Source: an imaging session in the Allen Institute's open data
# Strong gratings quiet the upper PV cells of visual cortex until the mouse runs

Parvalbumin (PV) interneurons are the fast brake of the cortex. They collect excitation from many neighbours and return inhibition close to the cell body, so a stronger stimulus ought to make them work harder. In the upper layers of this mouse's primary visual cortex they did the opposite. While the animal sat still, 20 of 24 upper PV cells became less active as contrast rose, and none became more active. When it ran, the relation reversed: a slow, strong grating that had lowered their signal by about 10% now raised it by 33%.

PV cells slightly deeper in the same column were far more varied. Yet one event united both depths. When the mouse began to move, even if it merely shuffled on its wheel, almost all the cells surged. The surge faded over about a minute, even if the mouse kept running.

## The cells and the experiment

The mouse was a 15-week-old male whose PV cells made the calcium indicator GCaMP6s. It sat head-fixed on a running disc and watched drifting gratings for about an hour, with no task. Eight stacked planes, each 400 µm wide, were imaged 9.5 times a second. The top plane, at 50 µm, showed a mesh of fine processes. The other seven gave 59 active cells, counting split or twice-seen cells once. I call the 24 cells at 104–246 µm "upper"; they lie in layer 2/3. The 35 cells at 308–400 µm are "deep", and probably span the bottom of layer 2/3 and layer 4. That boundary was drawn after seeing the responses.

Each of the 1,120 trials lasted two seconds and was followed by one second of grey. Gratings moved in eight directions, and 29 trials were blank. One block varied contrast from 5% to 80% at a drift rate of 1 Hz. The next varied drift rate from 1 to 15 Hz at 80% contrast. After six minutes of grey, both blocks were repeated. The mouse was still on 697 trials, ran on 197 and made smaller movements on the rest. Its sustained running all fell in the first 26 minutes.

A "response" here is the change in fluorescence from just before a grating to its final second, as a percentage of the cell's average brightness above background around that time. The tissue drifted, probably in depth, and 33 cells brightened or dimmed more than twofold over the hour, a dozen of them more than fivefold. The findings therefore rest mainly on interleaved trials, and their signs are more secure than their exact sizes. Uncertainties are standard errors across trials or movement bouts. All measurements come from this one session.

## At rest, contrast turns the upper cells down

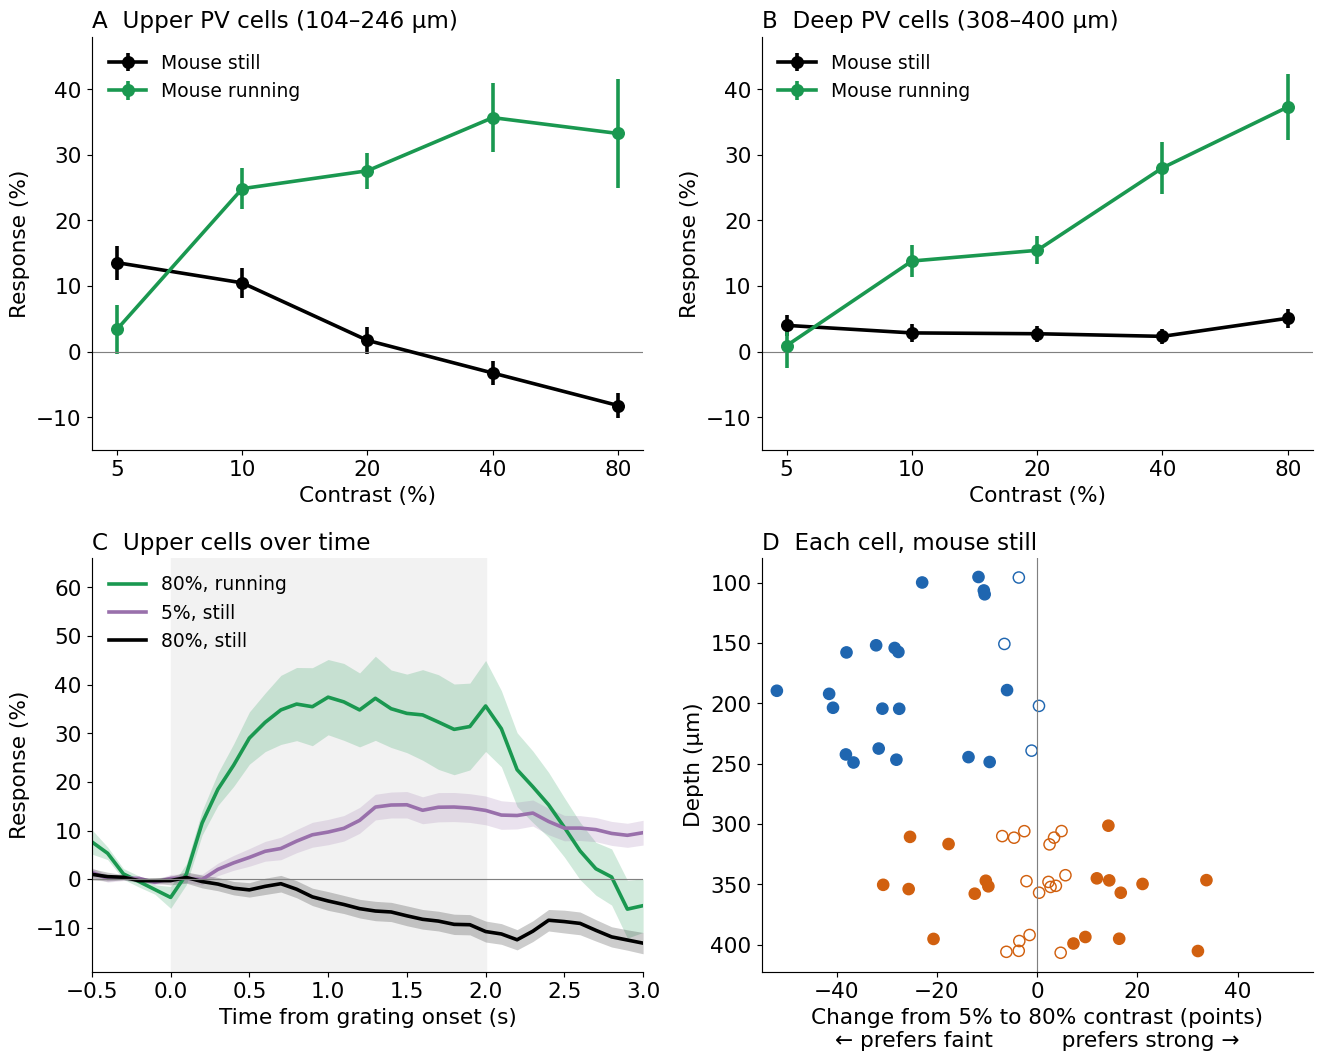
In the still mouse, the upper cells responded to contrasts of 5, 10, 20, 40 and 80% with changes of +14, +10, +2, −3 and −8% (panel A, black). The decline was present in every upper plane (panel D; filled dots are cells that differ from shuffled trials). It appeared in both contrast blocks, which began 34 minutes apart, and the cells kept their individual contrast slopes from one to the other (correlation 0.82). The same number of cells, 20, showed it after light from the surrounding processes was subtracted.

The deep cells look indifferent to contrast on average (panel B, black), but the average hides opposing groups. Ten rose with contrast, eight fell, and 17 showed no clear trend. Every cell that preferred strong contrast at rest lay deeper than 300 µm.

Do faint gratings excite the upper cells, or merely let them recover from strong ones? The few blank trials at rest gave +6 ± 5%, too uncertain to decide. The long grey period does suggest that gratings, taken together, held these cells down. When the contrast series resumed, the median upper cell dimmed by 26%, against 3% for the median deep cell. The upper cells had likewise brightened when the grey period began, so steady drift cannot explain both steps. Context mattered too. The 80%, 1 Hz grating gave +1% rather than −8% when it appeared among faster gratings, perhaps because the cells were already held down.

Other work suggests a mechanism. With similar gratings, Millman and colleagues (eLife, 2020) found that somatostatin interneurons prefer high contrast. VIP interneurons, which inhibit the somatostatin cells, prefer low contrast, as do many layer 2/3 pyramidal cells. Their circuit changed regime near 20% contrast, about where the upper PV response crosses zero here. My reading is that a large, strong grating recruits somatostatin cells, which inhibit the PV cells and the pyramidal cells that feed them. Deep PV cells with more direct thalamic drive could escape this. None of those partners was recorded here.

## Running reverses the sign

During running, the upper cells gave +3% at the lowest contrast, +25% at 10% contrast and +33% at 80% (panel A, green). Fourteen now rose significantly with contrast and none fell. The deep cells also rose, but more gradually, from +1% through +14% at 10% contrast to +37% at 80%. In the running mouse, then, the upper cells reached most of their range with a faint stimulus, while the deep cells kept grading contrast to the top.

The reversal does not come from comparing early running with late rest. Within the first half of the session, the 80%, 1 Hz grating changed the upper cells by −9.5 ± 3% on 34 still trials and by +33 ± 4% on 31 running trials. The mean response switched from negative to positive in 18 of the 24 cells. The running trials came from only seven bouts, but the upper average was positive in each. During smaller movements the upper contrast curve was flat, between the two extremes.

The two responses also had different time courses (panel C). Excitation during running was well under way within half a second. Suppression at rest built slowly through the whole grating, partly because the indicator is slow to fade.

Locomotion is known to raise PV activity during visual stimulation (Pakan and colleagues, eLife, 2016). A simple increase in gain, however, cannot turn a falling curve into a rising one. Running must change the balance between a grating's excitatory and suppressive effects. It might strengthen the feedforward drive, or weaken the suppression through VIP cells. No pupil data were available, so arousal and locomotion cannot be separated as causes. Either way, the activity of these inhibitory cells says little about stimulus strength unless the animal's state is known.

## Fast gratings suppress at rest and fail to excite during running

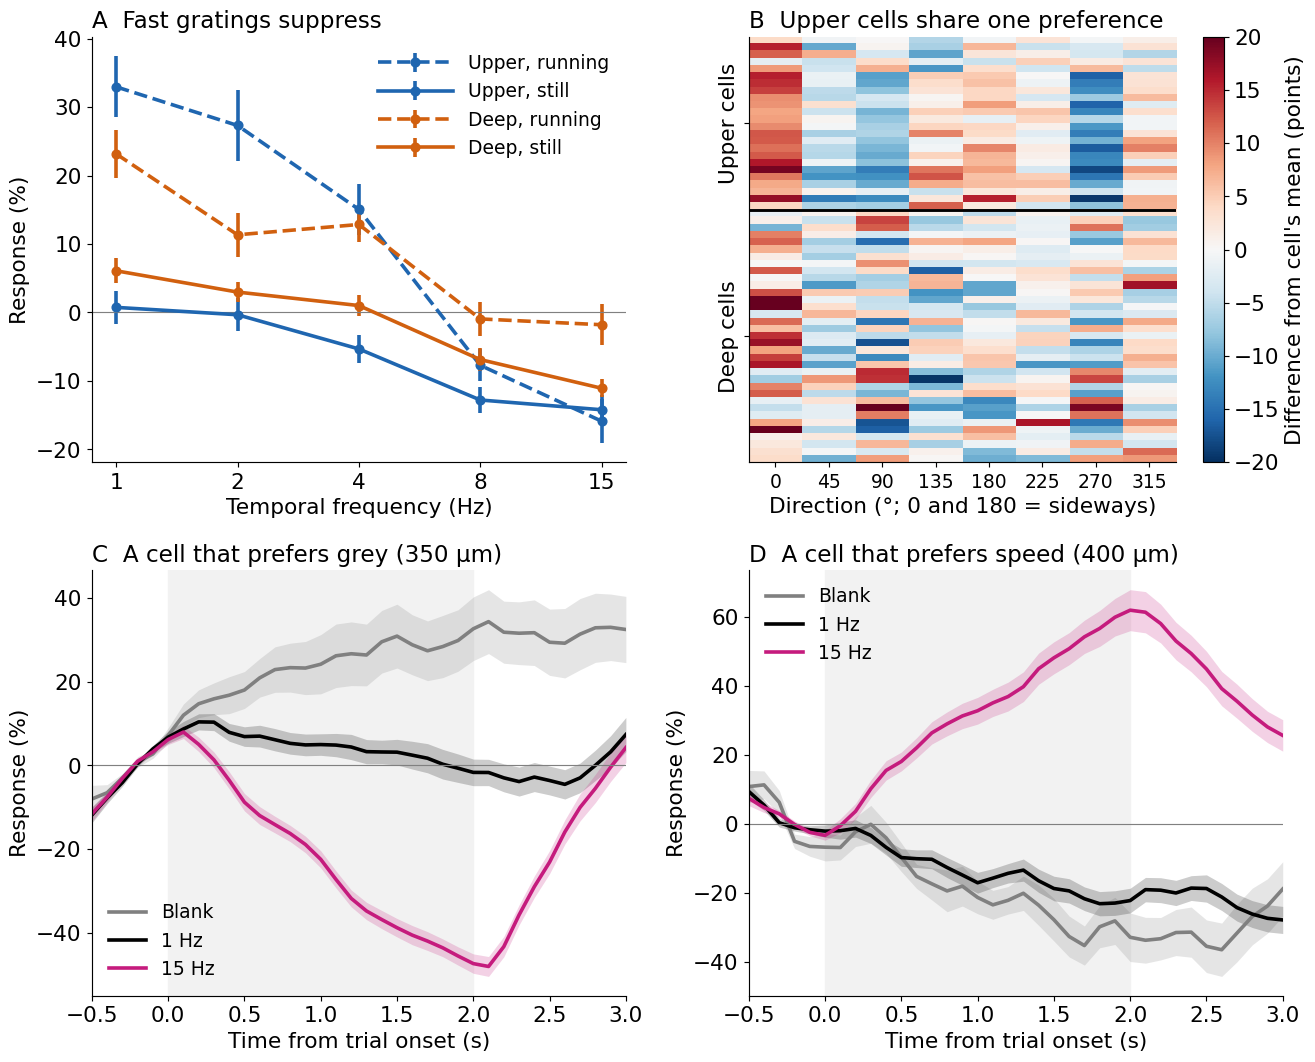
Fast motion suppressed more cells than high contrast did (panel A). Of the 59 cells, 39 did best at 1 Hz, the slowest rate shown. At 15 Hz, when the bars sweep by at 375 degrees per second, 48 cells fell significantly below their pre-stimulus level in the still mouse. The upper cells fell by 14% and the deep cells by 11%. This was more than the fading of the previous response. Neither group fell on blank trials at rest, and both rebounded within a second of the grating's end, by 16 and 9 percentage points.

The strong responses of the running mouse also vanished at high speed. The upper cells slid from +33% at 1 Hz through +15% at 4 Hz to −16% at 15 Hz, and the deep cells from +23% to about zero. Here much of the upper cells' fall may be simple fading, since the five blank trials during running gave −10%. Fast gratings that moved up or down did take them clearly lower (−25%).

The simplest account has two inputs. One is excitatory, prefers slow motion and grows with running. The other is suppressive and still works at high speed. Suppression need not mean direct inhibition, because a fast grating could also withdraw the ongoing excitation that keeps PV cells active on a grey screen.

## The upper cells share a preference; the deep cells are split

Nearly all the cells, 57 of 59, were measurably affected by direction, but the two depths were organised differently (panel B; each row is a cell). Twenty-one of the 24 upper cells were significantly more active for sideways motion than for up-and-down motion, and none showed the reverse. The gap averaged 15 percentage points in the first half of the session and 17 in the second. It persisted at rest and during running. It also shaped the suppression: at 8 and 15 Hz, the upper cells fell by 27% for up-and-down motion but only 6% for sideways motion. In the contrast series at rest, strong gratings lowered them by 14% when moving up or down, and not at all when moving sideways (+4%).

Among the deep cells, 17 favoured sideways motion and 10 favoured up-and-down. This variety was not noise. A cell's direction tuning in one half of the session matched its own tuning in the other half equally well at both depths (correlations of 0.69 upper and 0.73 deep). It matched the tuning of other cells in its group at 0.40 for the upper cells, but only 0.06 for the deep ones, where the two opposed camps cancel.

The depths also differed with no stimulus. On the grey screen, with the mouse still, pairs of upper cells fluctuated together with a mean correlation of 0.43, against 0.16 for deep pairs. The gap remained between cells in separately scanned planes, and after allowing for the noisier signals at depth.

The upper cells probably sample one common pool of input, and may be further tied together by the electrical synapses that PV cells are known to form. The deep cells seem to draw on more varied inputs. The origin of the sideways bias is open. It could be inherited from the visual pathway, depend on this patch's place in the visual field, or involve eye movements, for which no data were available.

## Starting to move matters more than running

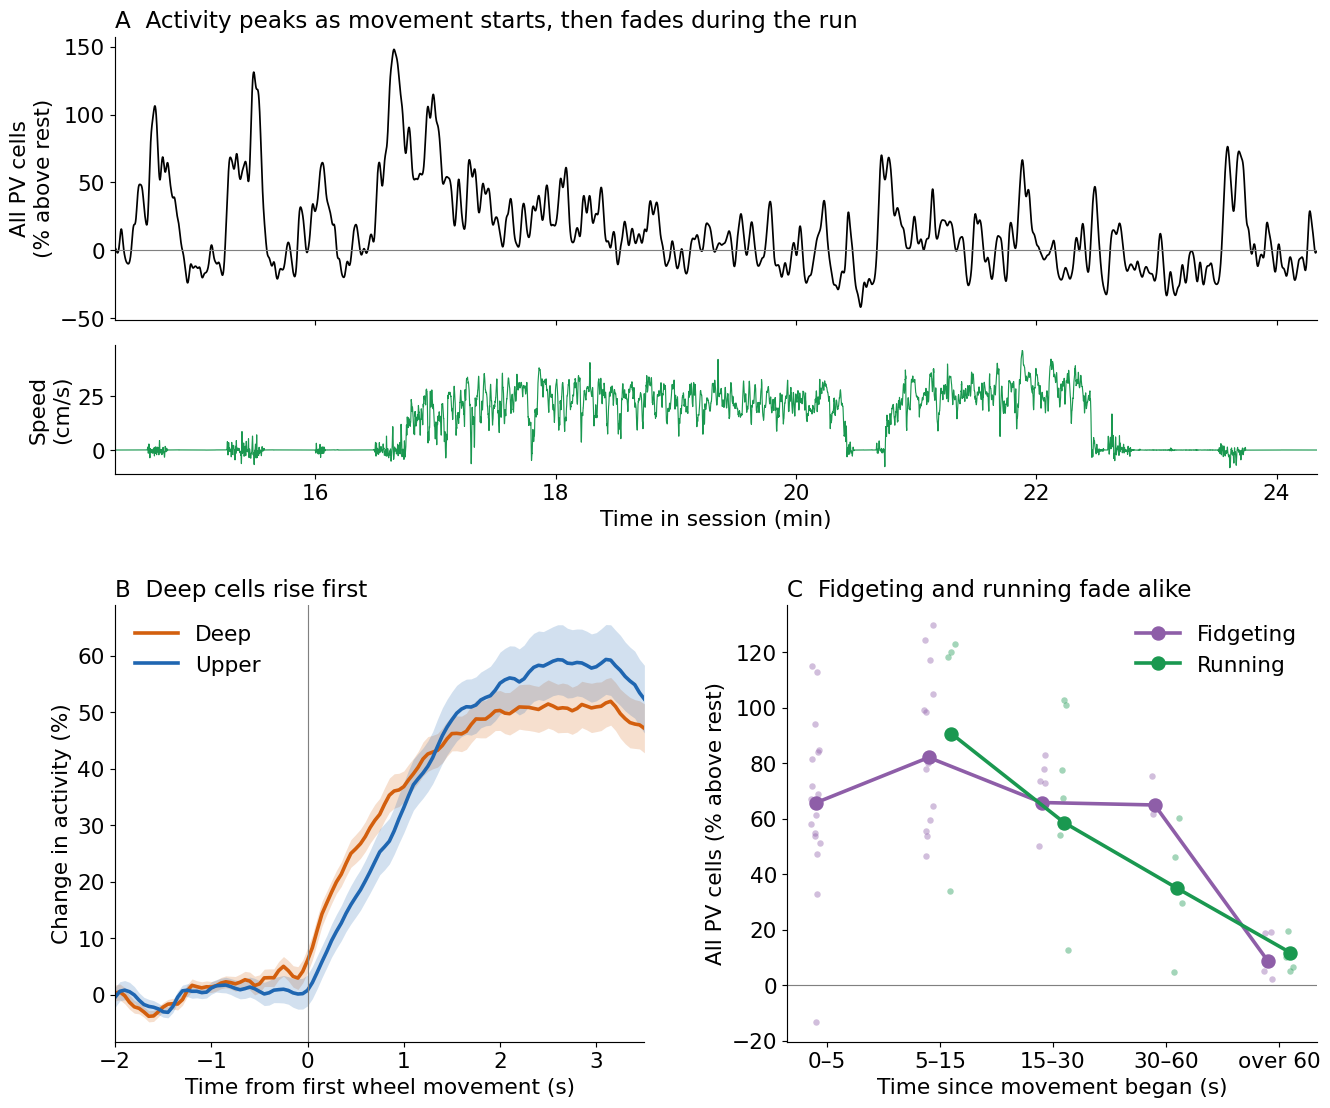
The mouse began to move 45 times after at least eight seconds of stillness. Within about three seconds the PV population rose by 50% on average, more than its mean response to any contrast or drift rate. Fifty-two cells rose significantly and none fell. Onset times shifted at random never produced more than 11%. Most of these movements went nowhere, as the wheel just rocked back and forth. The 30 bouts that covered less than 10 cm still produced a 49% rise.

The surge did not last (panel A). In four long bouts, the population stood 39–119% above rest during the first 15 seconds. After the first half minute it averaged only 5–29%, although the mouse was by then moving faster. These late figures are the less certain, because the image background dimmed during runs; without allowing for that, they lie around zero. Within running, speed hardly mattered.

Over the first half of the session, the cells were more active during fidgeting than during running, at 59% against 28% above rest. But fidgets were brief and runs were long, and at equal times since movement began the two were much alike (panel C; small dots are bouts). In the first half minute, fidgeting gave 72% and running 69%. Beyond a minute, running gave 12%, and the fidgets that accompanied those long runs gave 9%.

A shift of focus is an unlikely cause of the surge. Cells that were drifting into focus and cells that were drifting out both brightened, whereas a displacement should push them in opposite directions. The surge also occurred on the grey screen, though at about half the size (26%, six onsets). There the 17 cells above 200 µm rose by only 14 ± 9%, against 55% amid gratings, so the shallowest cells may need visual input to join in fully.

That leans the same way as Dipoppa and colleagues (Neuron, 2018), who found that, on a grey screen, PV cells above 300 µm were slightly negatively correlated with running speed and deeper ones positively correlated. Brief surges, however, would be largely missed by a correlation with speed. The cells here seem to report the change from rest to activity more than locomotion itself. A burst of neuromodulatory or motor-related input that then adapts would fit.

## The surge starts deep and gives almost no warning

The deep cells reached half of their movement response 0.50 seconds after the wheel first moved, and the upper cells at 0.89 seconds (panel B). The lag of about 0.4 seconds (95% interval 0.27–0.49) was the same in both halves of the session. It is far longer than the scanning delay between planes, and it remained after accounting for cell brightness. Nor is the indicator simply slower in the upper cells, because both groups reached half of their visual response in about 0.35 seconds. The delay is too long for a single synaptic relay. My guess is that the deep cells receive a quick movement-related input, perhaps through the thalamus, while the upper cells follow a slower change in their local network.

In the second before movement, the population showed no clear change (+2.0 ± 1.3%). The pattern across all cells distinguished an imminent movement from continued rest only 57% of the time, within the range of chance. In the first half second after onset, that figure was 92%. Two deep cells rose by 13% and 20% in the last half second before the wheel turned, though among 59 cells only the first was clearly beyond chance. They may anticipate movement, or respond to whisking or postural changes that the wheel cannot register.

## Two cells at opposite extremes

Two other deep cells show how much the averages conceal (panels C and D of the second figure). One, at 350 µm, preferred an empty screen. It climbed by 29% on average when a grating was omitted, declined steadily with contrast, and dropped by 39% at 15 Hz, rebounding as soon as the grating ended. It resembles the "suppressed-by-contrast" neurons that Millman and colleagues found mostly among VIP cells.

The other, at 400 µm, was nearly its mirror image. It fell by 28% on blanks and 19% on strong 1 Hz gratings, probably as earlier responses faded, but rose by 49% at 15 Hz. Both cells kept these profiles across the two halves of the session. The second shows that a strong signal about very fast motion does reach this column. A cell of that kind could supply some of the suppression its neighbours undergo, although nothing here demonstrates a connection.

## A few cells give the state; direction takes dozens

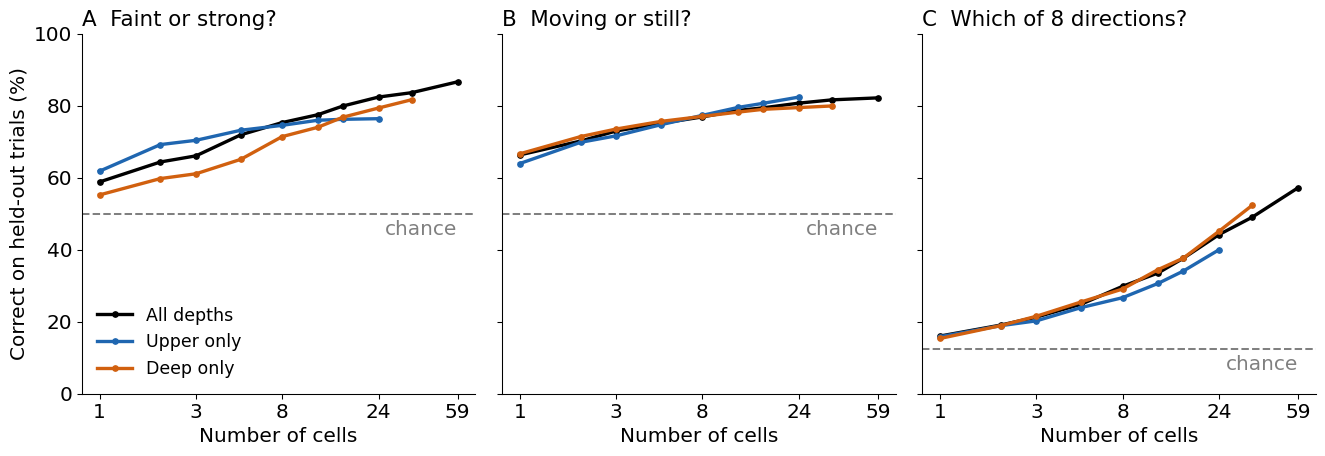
Coarse facts could be read from very few cells, judged on held-out trials. The activity level of one random cell told moving from still 66% of the time, five cells 75%, and all 59 only 82%. In the still mouse, five upper cells told faint gratings (5–10%) from strong ones (40–80%) 73% of the time. Using all 24 raised this only to 76%, as expected of cells that share both their signal and their fluctuations. Deep cells were poorer singly but kept adding information, reaching 82% with 35 cells. Both depths together reached 87%.

Direction was spread more thinly. For strong gratings at 1–4 Hz, with chance at 12.5%, one cell gave 16%, eight gave 30%, 24 gave 44% and all 59 gave 57%, with no sign of a ceiling. The upper cells were only modestly worse than an equal number of deep cells (40% against 45%). They therefore carry individual differences beneath their shared bias, and are not mere copies of one another.

## What this suggests

In this column, PV cells did not form a single pool that tracks stimulus strength. The upper cells acted largely together. They were active on a grey screen, turned down by strong or fast gratings at rest, and driven by slow gratings once the mouse ran. The deep cells were diversely tuned and responded sooner to movement.

Lower PV activity need not mean that pyramidal cells are released. Cortical excitation and inhibition are tightly coupled and often fall together (Sanzeni and colleagues, eLife, 2020), so the whole upper network may have been quieter. The cells studied were also sparse, 5 to 16 per plane, and were identified by their genetic label alone, so they may be a particular subset of PV cells. Recording their pyramidal and somatostatin neighbours at the same time would show whether strong gratings at rest reduce inhibition or hand it to another cell type.

